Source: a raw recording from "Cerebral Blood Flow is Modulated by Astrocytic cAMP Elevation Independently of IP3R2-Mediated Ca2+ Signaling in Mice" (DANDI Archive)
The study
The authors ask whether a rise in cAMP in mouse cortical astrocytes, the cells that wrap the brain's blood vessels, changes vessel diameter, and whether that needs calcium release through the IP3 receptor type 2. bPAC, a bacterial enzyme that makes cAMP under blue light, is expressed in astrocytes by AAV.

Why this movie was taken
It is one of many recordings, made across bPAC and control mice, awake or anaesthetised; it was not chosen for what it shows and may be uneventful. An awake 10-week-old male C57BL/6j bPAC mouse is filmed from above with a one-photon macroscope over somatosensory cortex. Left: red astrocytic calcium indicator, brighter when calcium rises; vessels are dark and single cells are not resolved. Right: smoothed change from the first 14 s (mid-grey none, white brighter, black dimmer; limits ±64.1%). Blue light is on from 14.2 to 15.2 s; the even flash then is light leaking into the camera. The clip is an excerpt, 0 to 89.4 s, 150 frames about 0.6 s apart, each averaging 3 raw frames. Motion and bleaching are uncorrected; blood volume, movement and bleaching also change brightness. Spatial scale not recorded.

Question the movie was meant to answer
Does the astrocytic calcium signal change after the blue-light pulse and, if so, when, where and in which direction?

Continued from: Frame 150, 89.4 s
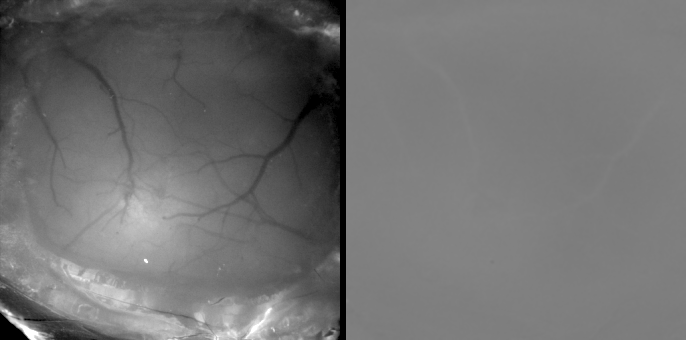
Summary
Astrocytes tile the cortex and wrap its vessels. Blue light makes their bPAC produce cAMP, while IP3 is their best-known trigger for releasing stored calcium. During the 14 s baseline the population was quiet apart from shared ups and downs of a few percent, larger in cortex than in the margin and so probably from the awake tissue. The pulse (14.2 to 15.2 s) added light leak, but the cortical signal kept climbing after it ended, very probably as calcium rose in many cells at once. It peaked near 16.2 s at about 48% in typical cortex, strongest in the heavily labelled patch, and fell to about 34% above baseline by 18.0 s and 20% by 22.2 s, probably as pumps returned calcium to stores or out of the cells. It then hovered between 12 and 20%, and was about 15% at 32.4 s. Broad rises of about 10% crested near 35 to 36, 46.8 and 80 s, with a smaller one at 65.4 s; calcium and blood volume could both contribute. The signal was near baseline at 70.2 s and again from 87.6 s. Pial vessels never clearly changed width, though both main trunks brightened about 1% more than nearby tissue at times from 64.8 s on.

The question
Largely answered for direction, time and place. The astrocytic calcium signal very probably increases after the pulse. The flash at 14.4 s is mostly leak and 15.0 s is mixed. The best evidence is 15.6 to 16.2 s, when cortex keeps brightening in the dark; the upper margin falls back at 15.6 s and all margins stay well below the cortex. The rise covers most of the cortex, is greatest in the heavily labelled patch, with a weaker focus in the opposite cortex, and has no travelling front. Half of it is gone by about 20 s and most by 24 s, with a tail beyond; no decrease below baseline is convincing. Its onset is hidden by the leak. Three further awake bPAC recordings also peak near 16.2 s, whereas a control mouse is back near baseline by 17.4 s, which favours bPAC as the cause. Blood volume blurs the tail, only one control was compared, and nothing here tests IP3R2.

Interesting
1. The calcium signal peaks only about two seconds after light onset and loses most of its size within ten seconds. cAMP might trigger release quickly and then lose its effect. Startle is less likely, because this mouse also responds under anaesthesia and a control mouse does not respond. I am confident of the timing and fairly confident that bPAC is needed, but not of the route. Test with a cAMP sensor, more controls, IP3R2-lacking mice and noradrenergic blockers.

2. The cortex shows later rises of similar size near 35 to 36, 46.8 and 80 s. Rises at least as large occur in an awake control mouse and none in this mouse under anaesthesia, so they probably belong to the awake state rather than to cAMP. I am confident that they are real tissue signals, unsure how much is calcium and how much blood. Test by tracking pupil and movement, with long unstimulated baselines and a calcium-insensitive reference fluorophore.

3. Pial trunks brighten slightly more than the tissue at 64.8 s, 72.0 s and from about 76 s, and the central vessel does so most near 82 s. Less blood or a few percent narrowing is possible there, with low confidence. The bright lines at 88.8 to 89.4 s mostly reflect tissue dimming around nearly unchanged vessels. Test with motion correction, a plasma dye and diameter measurements in longer recordings.

